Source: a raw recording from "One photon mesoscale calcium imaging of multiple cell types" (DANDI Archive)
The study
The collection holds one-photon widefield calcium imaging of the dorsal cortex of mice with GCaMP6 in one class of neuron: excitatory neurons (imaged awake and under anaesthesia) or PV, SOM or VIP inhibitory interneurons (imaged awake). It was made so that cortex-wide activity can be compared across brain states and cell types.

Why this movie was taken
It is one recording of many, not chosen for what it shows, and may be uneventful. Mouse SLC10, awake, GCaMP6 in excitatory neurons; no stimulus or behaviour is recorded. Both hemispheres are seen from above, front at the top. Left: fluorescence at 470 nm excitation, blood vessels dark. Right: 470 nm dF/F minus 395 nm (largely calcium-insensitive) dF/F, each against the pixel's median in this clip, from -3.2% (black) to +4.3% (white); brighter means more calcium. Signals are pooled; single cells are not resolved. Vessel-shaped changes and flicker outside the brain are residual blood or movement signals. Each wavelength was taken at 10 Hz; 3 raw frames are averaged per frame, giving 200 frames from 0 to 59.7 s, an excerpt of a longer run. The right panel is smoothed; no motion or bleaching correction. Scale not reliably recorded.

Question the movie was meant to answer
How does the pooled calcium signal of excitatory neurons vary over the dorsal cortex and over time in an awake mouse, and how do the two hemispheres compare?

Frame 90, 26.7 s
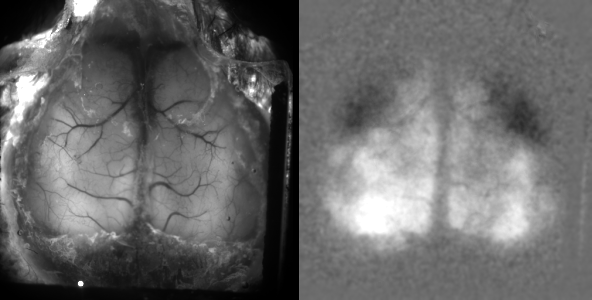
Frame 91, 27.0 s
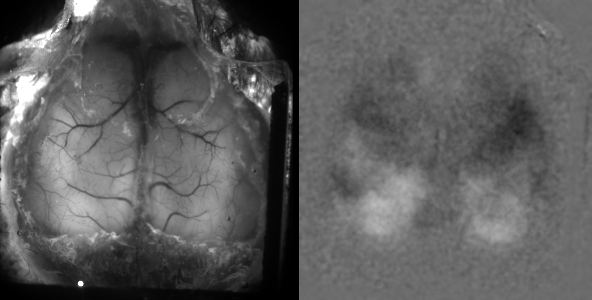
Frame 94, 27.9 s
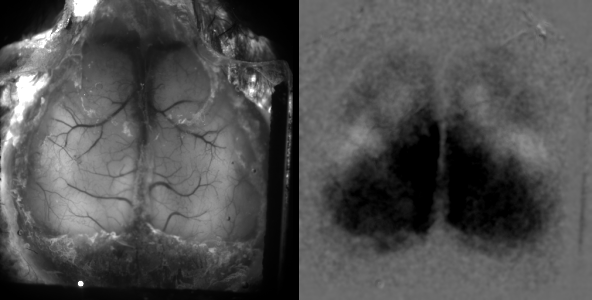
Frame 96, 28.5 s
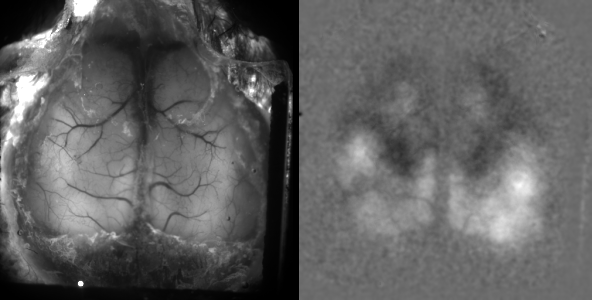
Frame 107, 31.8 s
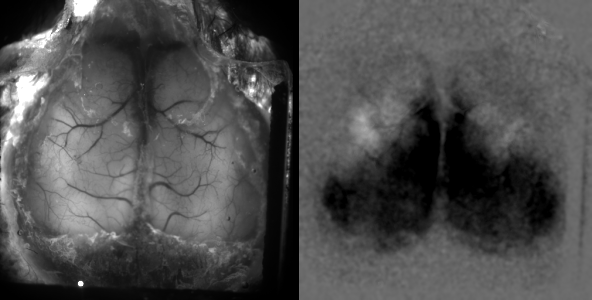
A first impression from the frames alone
The barrel-motor layout also appears with its sign reversed: all four spots low together at 28.8 s. The notes list only co-activations of this pair. At 28.8 s (frame 97) paired medial frontal and paired lateral patches are below their medians together, near the places that rose together at 1.5 s and 18.6 s, while oblique central strips between them and small visual foci are raised. Lateral cortex was active on both sides only 0.3 s earlier. A pair that falls together as well as rises suggests a shared drive that can be withdrawn or actively inhibited, rather than only occasional joint recruitment by whisker movement. That mechanism is inference, and one clear inverse example is little evidence.

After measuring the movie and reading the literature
Whisker and motor cortex also dim together
In one awake mouse, the probable motor and whisker-touch areas on both sides of the cortex were less active together in 34 of 200 frames, about as often as they were more active together, which is what areas whose activity simply rises and falls together would show.

The frontal motor area and the whisker (barrel) area of mouse cortex are connected with each other and with their partners across the midline, so they often brighten together. The first reader saw the opposite at 28.8 s: all four spots dark, with central strips and visual foci bright. Is this a special, perhaps inhibited, state?

First, the limits. My main test has little power: planting up to 10 inverse frames went unnoticed, so a rare special state is not excluded. Whisker video and the raw 10 Hz and 395 nm frames were not available. Area names are inferred from position.

The event is real. In frame 97 the four spots are 1.1-1.8% below their medians and strips and foci 0.6-1.3% above; noise inside the brain is at most 0.03%. The lateral spots lose 3.3 and 2.3% in one frame, in the 470 nm light and hardly in the reconstructed reference there. Uncorrected 470 nm shows the full pattern weakly (rank 37) until slow drift is removed (rank 8). Motion was at most 0.007 px, by a method that recovered a planted shift.

It is not rare. All four regions are jointly low in 34 of 200 frames and jointly high in 36; lateral lows are plain in frames 9, 82 and 83. Only the exact combination with strips and foci raised is confined to 1 of 200.

Nor does it demand a new mechanism. The spots correlate at 0.68-0.81, and correlated signals measured from a median must fall together about as often as they rise. Surrogates with the same covariance and spectra gave 34 (25-42) joint lows against 32 real by the same method, and 17% of them contained the full combination by chance. Frame 97 is one of 9 frames in which all four regions drop over 1%, against 6 (3-10) expected. Frames 95 and 98-100 are also low in all four, so frame 96 is best read as a short rise on a lowered background. The dip is compatible with shared drive but adds no evidence for withdrawal or inhibition; excitatory-cell fluorescence cannot tell inhibition from reduced input.

The joint lows are robust to region placement only in this movie (54 of 60 placements). They are suggestive in the same mouse anaesthetised (34 of 60) and weak in four others (2-16 of 60).

The nearest paper opened, PMC5328594, maps barrel neurons to barrel and motor cortex on both sides and describes spike-locked cortical depressions; mirror-image patterns are known in mouse fMRI (PMC12948315). The record names no paper and searches found none. I conclude that this is most likely the low side of a known network's ordinary fluctuation.

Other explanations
1. Active inhibition or withdrawal of a shared drive (about 10%). For: lateral signal falls 3.3/2.3% in 0.3 s in the calcium channel; low power of my test. Against: frame 97 is 1 of 9 such joint drops, within the surrogate range, and the largest single drop is ordinary. Excitatory-cell widefield signal cannot separate inhibition from less input.

2. Blood or reference artefact (about 3%). For: uncorrected 470 nm scores frame 97 only -0.31, rank 37, and the whole-map 395 nm change from 96 to 97 has a similar pattern (-0.45) at a third of the size (63.8 vs 186.8). Against: in the regions the fall is in 470 nm; after slow drift is removed 470 nm alone scores -0.59, rank 8.

3. Processing (about 2% as sole cause). The median baseline makes 'low' relative, and subtracting a brain mean can create opposite signs; but the regions are low without that subtraction too. Three-frame averaging can merge events within 0.3 s, so whether strips and spots changed simultaneously at 10 Hz is unknown. The 59.7 s excerpt sets the median.

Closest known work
PMC5328594 (opened, passages): nearest. Widefield GCaMP in mice; spikes of single barrel neurons map onto barrel and motor cortex of both hemispheres, described as a consensus network; cortical calcium depressions time-locked to spikes are also reported. Same layout, and lows known. Differs: spike-triggered averages, not single spontaneous frames. Left as new here: only a count of joint lows in one minute of one mouse, which needs no new principle.

PMC12948315 (opened, passages): mouse fMRI has three co-activation patterns, each with a mirror 'anti-CAP'. Same idea of sign reversal; slower, blood-based, not this pair.

PMC5648115 (opened, passages): awake and anaesthetised GCaMP functional connectivity, homotopic motor correlation. Maps, not frames.

PMC10592480 (opened, passages): spontaneous fluctuations at rest in frontal, lateral somatosensory and visual cortex of awake mice.

PMC10764905 (opened): calcium/BOLD networks, one on barrel field for slow calcium. PMC11116703 (opened): no match for the words searched.

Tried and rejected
- Random smooth bilateral templates: median 1, 95th percentile 12 frames below -0.5, against 19 for this template. Passes the first reader's own refutation test, but shows only that the network is real.
- Lean towards positive events: mixed, so I no longer rely on it. Template-correlation skew 0.31 (surrogates -0.18 to 0.17) and brain-mean-relative skew 0.41 (-0.36 to 0.37) lie outside; projection skew 0.04 and raw region skew 0.25 (-0.48 to 0.46) lie inside. The template was built from chosen positive frames.
- Repetition under anaesthesia as firm evidence: withdrawn after region jitter.
- Rebound or rhythm: template-score autocorrelation near zero by 1.5 s, no lower than -0.11 to 3 s.
- Scripts 18 and 36 stopped partway; rerun in 23 and 38.
- Not available: raw 10 Hz frames, true 395 nm frames (mine is reconstructed from 8-bit panels), whisker video, SOM or PV recordings.

